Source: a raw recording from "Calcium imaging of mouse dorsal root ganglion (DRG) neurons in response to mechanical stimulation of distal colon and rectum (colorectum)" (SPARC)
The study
The authors image mouse dorsal root ganglia (DRG) kept ex vivo and still connected to the distal colon and rectum, to characterise how colorectal sensory neurons respond to mechanical and chemical stimuli and where they lie in thoracolumbar and lumbosacral ganglia. VGLUT2-Cre mice crossed with Ai95D express GCaMP6f (brighter when calcium rises) in VGLUT2 sensory neurons.

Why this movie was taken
It is one of many recordings, made across ganglia, animals and stimuli. This is the T12 ganglion of a male mouse, 25.8 weeks, zymosan group (treatment details not given). From the file name, the stimulus is probably graded colorectal distension, in steps from 15 to 60 mmHg; onset times are not recorded. Only a small share of a ganglion's neurons serve the colon. Top: widefield GCaMP6f fluorescence, reduced in size. Bottom: same field, aligned, showing each spot's rise over baseline relative to its surroundings (black none, white 6%), lightly smoothed in space and time. It hides field-wide changes; focus shifts, movement or debris can light it up, and rings or crescents during tissue shifts are probably dust. 175 frames, 0 to 34.8 s, one kept in 12, so brief events can be missed. Scale not recorded; the record's frame rate does not fit this file.

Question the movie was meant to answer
Do any neurons in this ganglion change calcium during the recording, and if so which, when and for how long?

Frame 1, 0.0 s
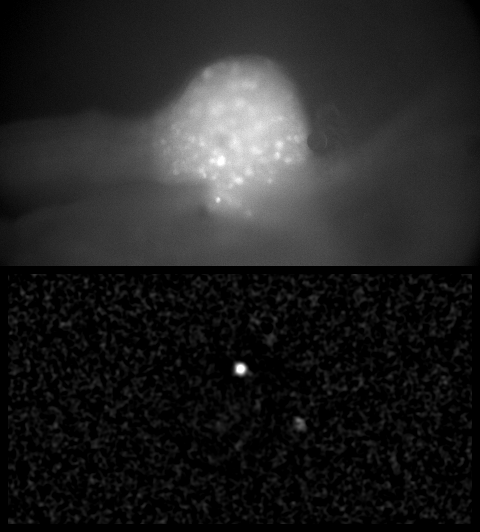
The T12 ganglion holds the cell bodies of primary sensory neurons, each sending one axon branch to the periphery and another to the spinal cord; the pale bands flanking the dome are probably its nerve and root. In thoracolumbar ganglia, a minority of these neurons reach the colon through the splanchnic nerves. Stretch opens mechanosensitive channels in their colonic endings, and the spikes travel to the soma, where voltage-gated channels admit calcium, which GCaMP6f reports. Graded distension, if that is the stimulus here, should separate low-threshold from high-threshold afferents; zymosan is used elsewhere to sensitise them.

At the start, one cell in the middle of the ganglion already has calcium well above its baseline, a compact soma-sized signal saturating the 6% scale, while nearly all its neighbours are at their own baseline. It could be firing spontaneously, answering an earlier or ongoing stimulus, or starting high and recovering; one frame cannot say. A weaker, patchy rise at the ganglion's edge may be another neuron or tissue movement. The small somata that shine most in raw fluorescence, clustered near the base, show no comparable rise, so their brightness probably reflects indicator level, steadily high resting calcium or sharper focus rather than a current response.

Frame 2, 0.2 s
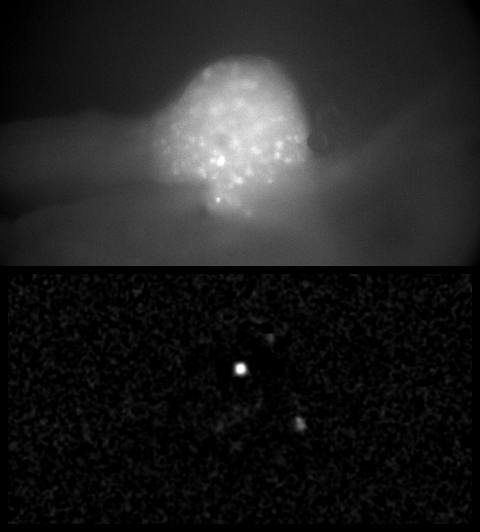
The ganglion's activity did not visibly change over this fifth of a second. The central neuron still holds raised calcium, with the same soma-sized outline. No neighbour has joined it, so there is no sign of a volley recruiting several afferents together. So short an interval says little about its firing: a large sensory soma probably takes a second or more to clear a calcium load through its pumps and mitochondria, and the signal is at the top of the scale, so a small rise or fall would not show.

The weaker rise at the ganglion's edge also persists in the same place, so it is not frame-to-frame noise. That fits a second neuron with modestly raised calcium, but a slight, lasting tissue offset beside the sharp ganglion margin would look the same, especially as temporal smoothing links neighbouring frames. A still fainter patch toward the top of the dome is too close to background to count as a response.

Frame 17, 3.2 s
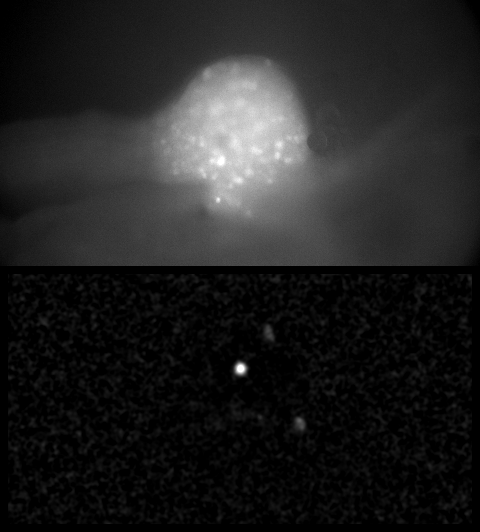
The central neuron is still holding its calcium high after about 3 s, longer than a single brief calcium transient would be expected to last. Repeated firing that keeps admitting calcium is the likeliest explanation: the contrast panel is saturated, but in raw fluorescence the soma stays level at about 12% above its later baseline, with no partial decline hidden beneath the ceiling. A large earlier load being cleared should already be falling, unless it also saturates the indicator. The neuron remains alone at this strength, so no volley has recruited its neighbours.

The faint patch near the top of the dome, which I set aside earlier as too close to background, has spread toward the rim since about 1.6 s and now approaches the patch at the lower ganglion edge. A small spot has also become clearer there in raw fluorescence. This could be a small neuron with modestly rising calcium, but the spot lies on the ganglion rim, where a slight tilt or focus shift could also bring a cell into view. The lower edge patch is steady, with no sign of a discrete response.

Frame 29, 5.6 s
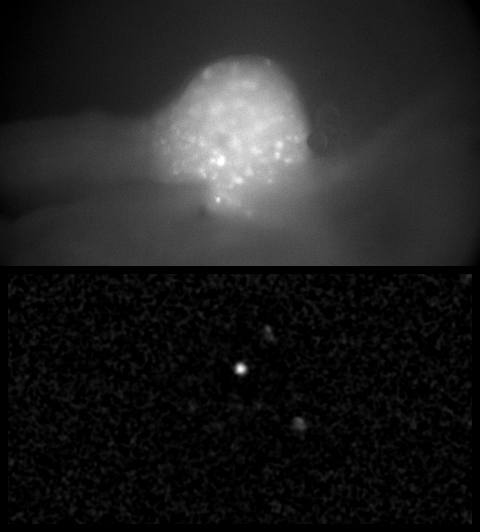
The central neuron is starting to lose its calcium: in raw fluorescence it leaves a flat plateau near 4 s, its saturated core shrinks from about 4.4 s, and by 5.6 s its signal has only just come below the top of the 6% scale. It keeps the same round, soma-sized outline, so calcium is probably falling throughout the cell body. GCaMP6f itself releases calcium within a fraction of a second, so this slow fall probably reflects the soma pumping out and buffering a large load, or a firing rate that is tapering off. The level plateau before it fits continued firing better than a load already being cleared when recording began, though a saturated indicator could also look level.

A second, much smaller response comes and goes. A compact soma toward the base rises from about 3.2 s, reaches about 35% of the scale at 4.0 s and is almost gone by 5.4 s. It is as strong as the lower rim patch and much rounder, so a brief spike burst is a better explanation than noise. Another faint spot just beside it appears at about 4.8 s and stays weak. The two rim patches fade only slightly.

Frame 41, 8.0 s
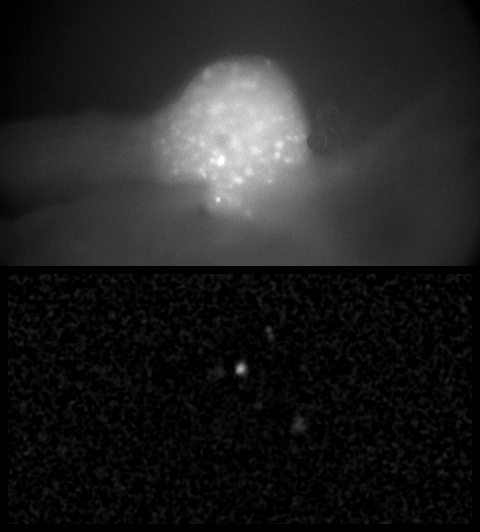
The central neuron keeps clearing its calcium: its signal falls smoothly, from just under the 6% ceiling to roughly two thirds of it in 2.4 s. No clear upward step interrupts the fall, so nothing here suggests a strong fresh burst of spikes, though sparse firing could hide within it. At this pace recovery would take several more seconds, which suits a large soma whose membrane pumps are working against calcium that mitochondria took up earlier and are now releasing, probably after a long or intense discharge. A focus drift is a less likely cause, because the neighbouring somata stay equally sharp in raw fluorescence.

Two small somata toward the base brighten weakly together at about 6.2-7.2 s. The one that rose near 4 s returns to about 18% of the scale, and the spot just beside it reaches about 28%; both are fading by 8.0 s. Brief, sparse firing in two neighbours would explain them, though they are weak. A faint, diffuse patch has appeared beside the central neuron by 8.0 s, still barely above background. The upper rim patch stays weak and nearly level while the lower one loses about a third of its strength.

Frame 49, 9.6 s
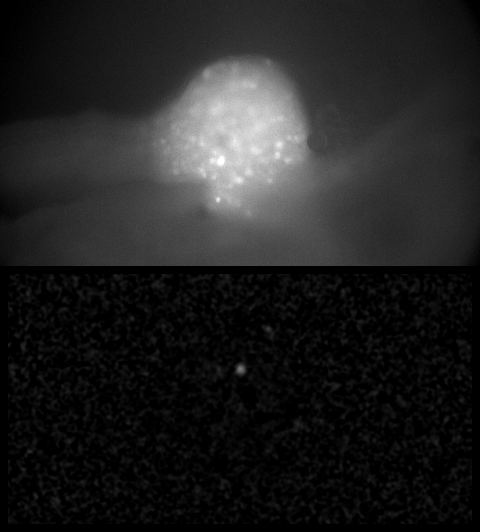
The central neuron goes on clearing its calcium, its signal dropping from about two thirds to just under half of the 6% scale in 1.6 s, with no upward step to suggest a new burst. The fall is about as fast per second as before, whereas passive recovery by one simple process should slow as calcium nears baseline. Firing may therefore have tapered off earlier and now stopped, or the membrane pumps and mitochondrial release may be holding clearance near a constant rate; the display is too coarse to choose. The soma-sized outline stays put, which still favours calcium over movement.

The diffuse patch I raised as a possible neighbouring response weakens a little near 9.2 s and is back at its earlier faint level by 9.6 s, about 15% of the scale. It is neither growing nor gone, so recruitment of a deeper neighbour stays open. The lower rim patch also fades to near background by about 9.4 s, while a faint upper one lingers. With no sharp onset in either, slight tissue movement or weak recovery both remain possible.

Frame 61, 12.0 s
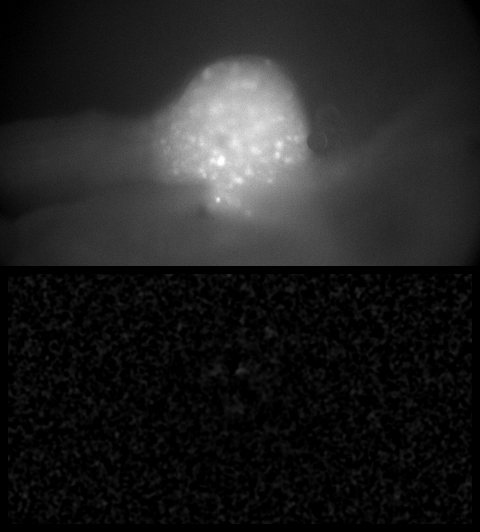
The central neuron has nearly finished clearing its calcium. Its signal falls from just under half of the 6% scale to a faint remnant by 12.0 s, with no upward step to suggest new firing. The elevation therefore lasted about 12 s within the recording, with its onset unseen. Membrane pumps have probably removed most of the load, and no renewed spike burst is refilling it. The remnant is a crescent rather than the round soma, so a slight tissue shift probably shapes what is left, and the exact moment of recovery is uncertain.

The diffuse patch beside it is still there: it strengthened a little near 10.0 s and nearly matches the fading neuron from about 11.2 s. A neighbour with a weak calcium rise, perhaps lying out of focus, could produce this. Its broad, changing outline and lack of a sharp onset fit tissue movement as well. No other neuron shows a clear response.

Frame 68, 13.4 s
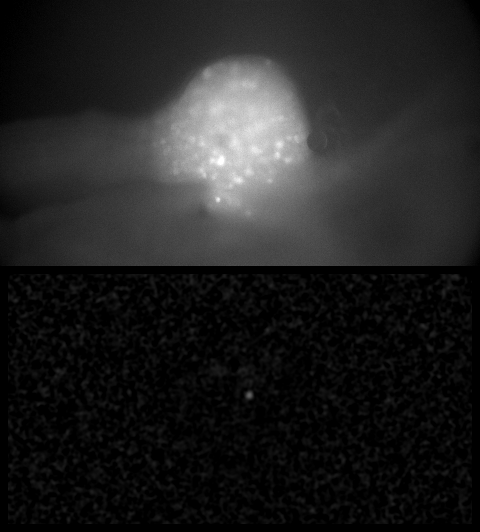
A second neuron now lets calcium in, the first strong onset caught in this recording after only brief, weak rises elsewhere. A compact, round signal emerges between about 12.4 and 13.0 s a short distance toward the base of the ganglion from the first neuron, and strengthens to roughly 40% of the 6% scale by 13.4 s. Its fixed outline and quick growth fit spikes arriving along its axon and opening voltage-gated calcium channels in the soma faster than pumps can clear the load. Tissue movement is less likely, because neighbouring somata show no matching rings or crescents. Temporal smoothing blurs the exact start, and the cause could be colonic stretch or spontaneous firing.

The first neuron's remnant fades further toward background over the same second, as does some of the diffuse patch beside it. The two cells therefore do not fire as one volley; they may differ in threshold or adaptation, or be unrelated in their input.

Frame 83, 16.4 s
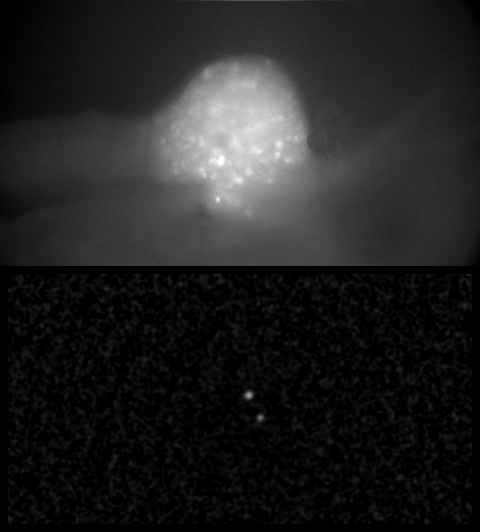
A third neuron joins in while the second keeps admitting calcium. It is the compact soma farther toward the base that rose briefly near 4 s. It reappears at about 14.0 s, stays near 15% of the scale for almost a second, then climbs to about a third by 15.4 s and 43% by 16.4 s. It starts about 1 s after the second neuron, so the overlapping activity is staggered. Rising colonic pressure crossing successive thresholds could produce that order, but independent spontaneous firing could too, and the earlier burst in this cell shows it was not waiting for its first drive.

The second neuron's calcium climbs until about 14.8 s, slips to about 40% by 15.6 s, then recovers to roughly two thirds of the scale. This dip and rebound probably reflect a pause and renewed spiking, though slight focus change is possible. The partial fall is quicker than the first neuron's decline, which suggests a smaller load or faster clearance.

A diffuse patch near the first neuron flares at 14.0 s alongside a faint basal spot, and is back to its earlier faint level by 14.8 s. The tissue is steady over that second, so a short burst in an out-of-focus neuron is likelier than movement.

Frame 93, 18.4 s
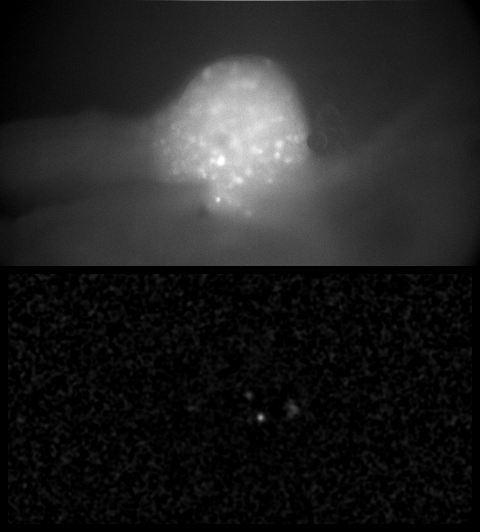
The second and third neurons now go opposite ways, so each is probably following its own spike train. The second neuron clears its calcium from about 17 s, falling from roughly two thirds of the scale to about a quarter by 18.4 s. Its firing has probably slowed or stopped, letting membrane pumps overtake entry. The third keeps admitting calcium and climbs from about 45% to roughly 65% over the same 2 s, so its firing probably continues. Opposite changes in two nearby somata are hard to explain by a shared focus shift. Recruitment by rising pressure could explain the third cell, but the second would then have to adapt under sustained stretch; unrelated spontaneous firing needs no such assumption.

A wider, irregular patch appears near the lateral rim at about 18.0 s and reaches roughly a quarter of the scale by 18.4 s. It lies among crowded somata near the ganglion margin, so it could be one or more neurons starting to respond or slight tissue movement.

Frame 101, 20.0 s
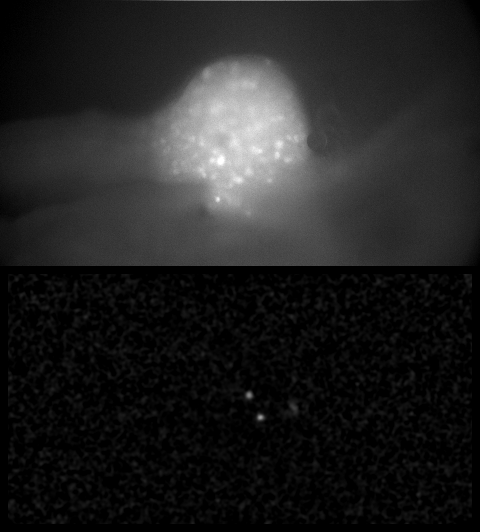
The second neuron fires again: its calcium keeps slipping to a faint remnant by about 19.2 s, then jumps from 19.4 s to roughly 55% of the scale by 19.8-20.0 s. This rise within about half a second, after a decline lasting some 2 s, is what a new spike burst should produce, with entry through voltage-gated channels outpacing slower clearance. With the earlier dip and rebound, it suggests intermittent bursting, so the fall I read as firing slowing or stopping was probably only a pause. Bursts could come from spontaneous activity or a change in the stimulus. Colonic contractions are a weaker candidate, because comparable preparations bathe the gut in nifedipine, which relaxes its muscle (PMC6513768); whether that was done here is not stated. Steady adaptation to held stretch explains bursts less well.

The third neuron holds near 60-65%, its climb now a plateau, probably because entry and clearance roughly balance. Its steadiness also argues against a focus shift lifting the second.

The lateral rim patch persists, spreads around 19.0-19.2 s and weakens by 20.0 s. It never condenses into a round soma, so tissue movement gains some support, though overlapping out-of-focus neurons remain possible.

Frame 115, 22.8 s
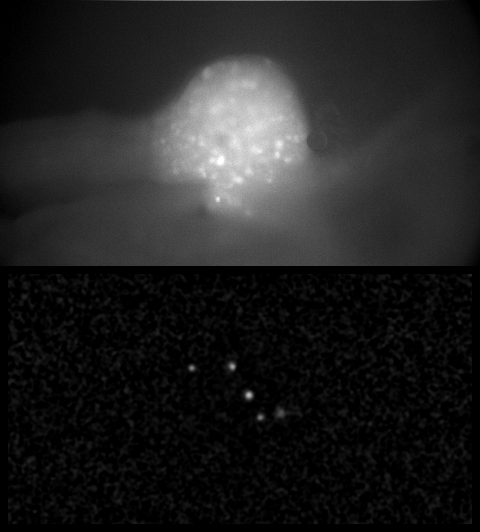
Activity now spreads to more neurons, with at least four compact somata holding raised calcium together by 22.8 s. A fourth neuron, a small soma on the opposite side of the ganglion from the rim patch, begins letting calcium in at about 20.2 s, is clear by 21.0 s, dips, then strengthens again to about half of the scale by 22.8 s. A soma in the middle of the ganglion follows from about 22.0 s, reaching roughly 60%. It lies about one soma diameter from the first neuron's place, while the second and third neurons have not moved, so it is a fifth neuron rather than the first firing anew; the first stays at baseline.

The second neuron climbs to about 70% by 21.0 s, eases to about 60% and is back near 70% by 22.8 s, so its spiking now looks more sustained than bursting. The third drops to about half and levels off, its firing probably slowing. Staggered recruitment fits rising colonic pressure, but independent firing fits as well.

The lateral rim patch fades to near background by about 21.4 s; another patch appears closer to the third neuron from 21.8 s, perhaps an out-of-focus neuron or tissue movement.

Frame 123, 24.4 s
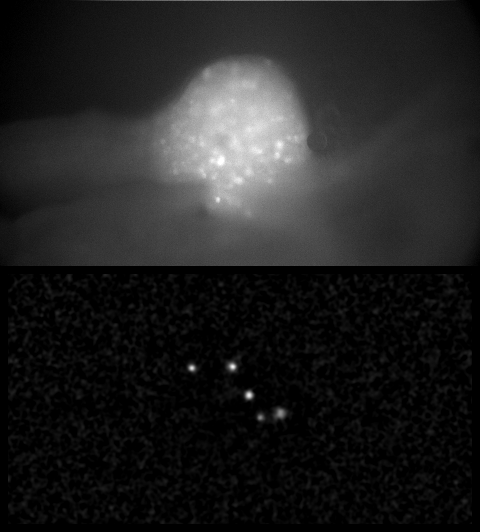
Several neurons now load calcium together. The fifth neuron, beside the first one's place, climbs from roughly 60% to over 90% of the scale. The second rises from about 70% to 90%, mostly by 23.6 s, and the fourth, across the ganglion, also strengthens steadily. Spikes are probably admitting calcium through voltage-gated channels faster than pumps remove it in all three. Simultaneous loading invites a shared drive such as rising colonic pressure, though the stimulus timing is unknown. Against that, none of the three rises in another distension recording of this ganglion at the same focal plane, so coincident independent firing remains at least as plausible.

The third neuron stays near half, so a common focus shift does not easily explain the others. Its firing may have adapted to a lower, steady rate that balances clearance.

The patch beside the third neuron roughly doubles by about 23.6 s, gains a brighter centre and then holds. It is a single rounded rise about half as wide again as the sharp somata, so a sixth active neuron, probably deeper and blurred by scatter, is more likely than the tissue movement I allowed, though its uneven outline could also hide two overlapping cells.

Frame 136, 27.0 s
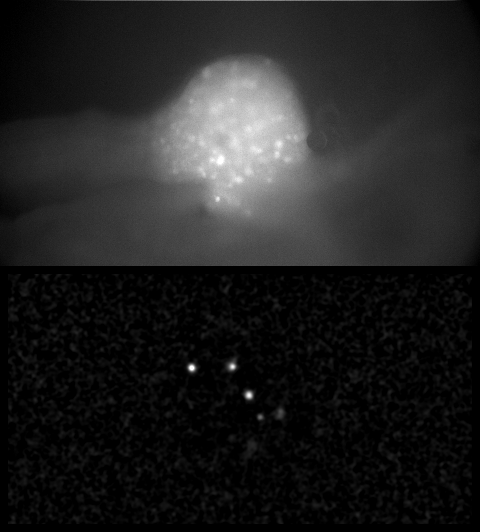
Three neurons now sustain high calcium while weaker signals fall away, so the active cells are separating into persistent and fading responders. The fourth neuron, the small soma across the ganglion, keeps loading calcium and reaches the top of the 6% scale by about 26.2 s, so any further rise is hidden in this display. The second and fifth neurons stay above 90%, probably because continued spiking admits calcium about as fast as pumps and mitochondria remove it. If the colon is being held distended, these would behave like slowly adapting afferents, but spontaneous tonic firing would look the same.

The third neuron drifts down only slightly, to roughly 40%. The diffuse patch beside it falls gradually to about half its earlier strength and becomes uneven again, which fits a deeper neuron clearing calcium but leaves tissue movement possible. Another faint, shapeless patch persists from about 25 s near the base, too weak to count as a response.

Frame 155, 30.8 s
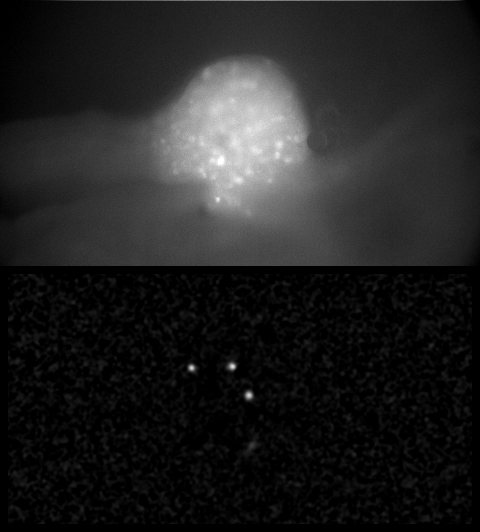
The third neuron is ending its response while three others keep most of their calcium. Its signal declines gradually, from about 40% of the scale at 27 s to 28% at 29.6 s, drops to about 15% by 30.0-30.2 s and is a trace near 10% by 30.8 s, about 17 s after it rose. Its firing was probably tapering through these seconds, with calcium entry falling below pump rate, rather than stopping abruptly. The decline takes several seconds, as the first neuron's did.

The fourth neuron drops from the top of the scale to roughly 75-80%, mostly by 29.6 s, then nearly levels. The second neuron eases down about 10% of the scale and the fifth slightly less. Their firing has probably slowed without stopping, as in slowly adapting afferents. A shared focus drift is a poor explanation, because a small tissue shift just before 30.8 s leaves all three almost unchanged.

The diffuse patch beside the third neuron shifts shape and is close to background by 29.6 s, leaving its neuronal identity unproven. The faint basal patch persists but stays shapeless, and no new neuron is recruited.

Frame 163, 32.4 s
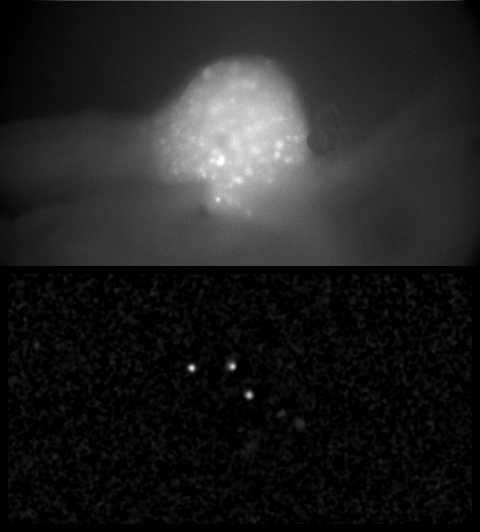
Three neurons keep their calcium high, so their firing probably continues, now at least 8 s after all three became active together. The fifth neuron barely changes and the second slips a little further. The fourth, across the ganglion, dips by about a quarter, from roughly 84% to 62% of the scale at 31.8 s, and is back near 90% by 32.4 s. That rebound fits a pause and renewed spiking, and because the fifth neuron holds level through it, a shared focus drift cannot explain it. A faint shoulder spreads on one side of the fifth neuron, perhaps a weakly active, out-of-focus neighbour or a slight tissue shift.

The third neuron has now reached background. Two weak patches brighten among the lateral somata, each where a patch was seen before: one from about 31.6 s at the place of the diffuse patch beside the third neuron, the other from 32.2 s at the place of the lower rim patch of the opening seconds. They reach only about a fifth of the scale. Return to the same spots suggests deep neurons firing again, but fixed structures uncovered by the small tissue shift near 30.7 s would do the same. The shapeless basal patch weakens.

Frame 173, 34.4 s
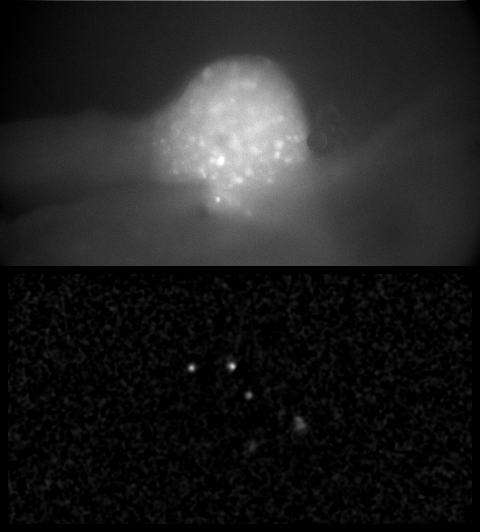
The three persistent neurons now part ways, so each is probably following its own firing rate. The second neuron clears calcium gradually, from about 70% to just over 40% of the scale, over 21 s after its onset. Its spiking has probably slowed enough for pumps to outpace entry. The fifth neuron barely changes, so it is probably still firing, and its steadiness makes a shared focus drift unlikely. The fourth, across the ganglion, reloads to the top of the scale at about 33.2 s and then falls to about two thirds by 34.4 s. With its dip near 31.8 s, that suggests firing in bursts a few seconds long rather than a smooth recovery.

The lower rim patch strengthens from about a fifth to roughly a third of the scale and persists, while its weaker companion peaks at about a quarter near 33.2 s and fades by 34.4 s. Their separate courses make weak recruitment of deep neurons more plausible than one tissue movement, but the rim patch's uneven outline leaves overlapping cells or a local shift possible. The basal patch strengthens faintly again, so its earlier weakening was not a clear recovery.

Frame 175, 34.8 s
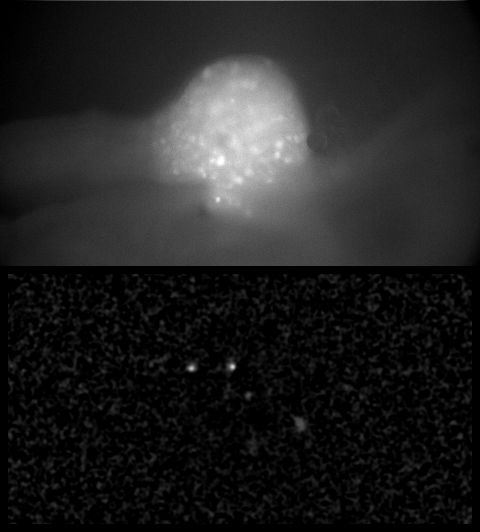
The second neuron continues to clear its calcium, dropping to about a third of the scale, so its firing has probably slowed further or stopped. The fifth neuron holds steady and was probably still firing when the recording ended. The fourth, across the ganglion, shows no clear further loss, so its late dimming does not establish recovery. Background grain grows in this last frame, probably because smoothing has fewer frames to average, so finer changes cannot be trusted. The lower rim patch stays near a third, still unresolved, and the basal patch is near the grain.

Over the recording, five somata gave clear calcium rises lasting from about 12 to 22 s, three of them still raised at the end, and a sixth, probably deeper neuron rose for several seconds near 24 s. Their staggered onsets and separate recoveries would fit colonic afferents with different thresholds and adaptation. However, only the third repeats its rise in another distension recording of this ganglion, and none of the five does so in a distension recording at the same focal plane, so spontaneous or otherwise unlocked firing explains most of them at least as well.

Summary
VGLUT2 sensory neurons in this T12 ganglion have their somata here and send axons to peripheral targets. In a few of them those targets probably include the colon; in mouse tracing, T12 labels mainly from the proximal colon and the distal colon mainly from L6 (PMC11263295). Spikes reaching a soma open voltage-gated calcium channels, and GCaMP6f reports the calcium until pumps and mitochondria remove it. One central neuron began with high, level calcium, declined from about 4 s and was near baseline by 12-13 s. A second rose at about 13.0 s. A third gave a brief rise at 4 s and a long one from 14.0 s. A fourth, across the ganglion, rose at 20.2 s. A fifth rose near 22 s, one soma diameter from the first, which stayed quiet. A blurred, probably deeper sixth rose for several seconds around 24 s. The third faded gradually and reached baseline by about 31.5 s, and the second fell to about a third of the scale by the end. The fourth, fluctuating, and the fifth, steady, were still high at 34.8 s. Independent time courses argue against a shared focus shift.

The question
Partly answered. Yes, calcium changed clearly in five somata and probably a sixth. The first was high from before 0 s until 12-13 s. The second was active from about 13.0 s to the end, with a near-complete fall at 19.2 s. The third was active from 3.2 to 5.4 s, weakly near 6.8 s, and from 14.0 to about 31 s. The fourth lasted from 20.2 s to the end, the fifth from 22 s to the end and the sixth from 21.8 to about 29 s. The frames at 0.0 and 8.0 s show the first high and decaying, 18.4 s shows the second and third, and 27.0 and 34.8 s show the sustained responders. The start of the first and the ends of the second, fourth and fifth fall outside the movie. The rim and basal patches are unresolved. Absolute durations depend on an assumed frame rate, and without stimulus times none of this can be tied to distension. In another distension recording at the same focal plane, and in a mucosal flow recording, none of the five responded clearly although other somata did.

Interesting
1. The first neuron stayed quiet while its immediate neighbour fired. This could mean unrelated targets, different thresholds, or desensitisation after earlier firing, and it gives no sign of strong electrical coupling between them. I am confident they are two cells, but not of the reason. Confocal imaging with repeated, pressure-logged distensions, then dye coupling, would test this.

2. The second neuron's calcium dipped at 15.4-16.0 s, nearly vanished by 19.2 s, jumped at 19.4-20.0 s, then stayed high; the fourth dipped and rebounded at 31.8-33.2 s. Separate bursts arising in each ending could do this. Colonic contractions are less likely if the bath held nifedipine, as in a similar preparation (PMC6513768). The rebounds are clear, their cause a guess. Recording colonic pressure and motility, then blocking the nerve between colon and ganglion with lidocaine, would show whether the bursts come from the periphery.

3. The third neuron, alone among the five, shows a similar course in another distension recording of this ganglion at a neighbouring focal plane: a short early rise, a second from about 14 s and recovery by about 32 s. It may be the best candidate for a colonic mechanosensitive afferent. Confidence is moderate to low, because slow rises can match by chance and the cell stayed quiet in a third distension recording. Repeated distensions with logged pressure, interleaved with sham runs at one focal plane, would decide.

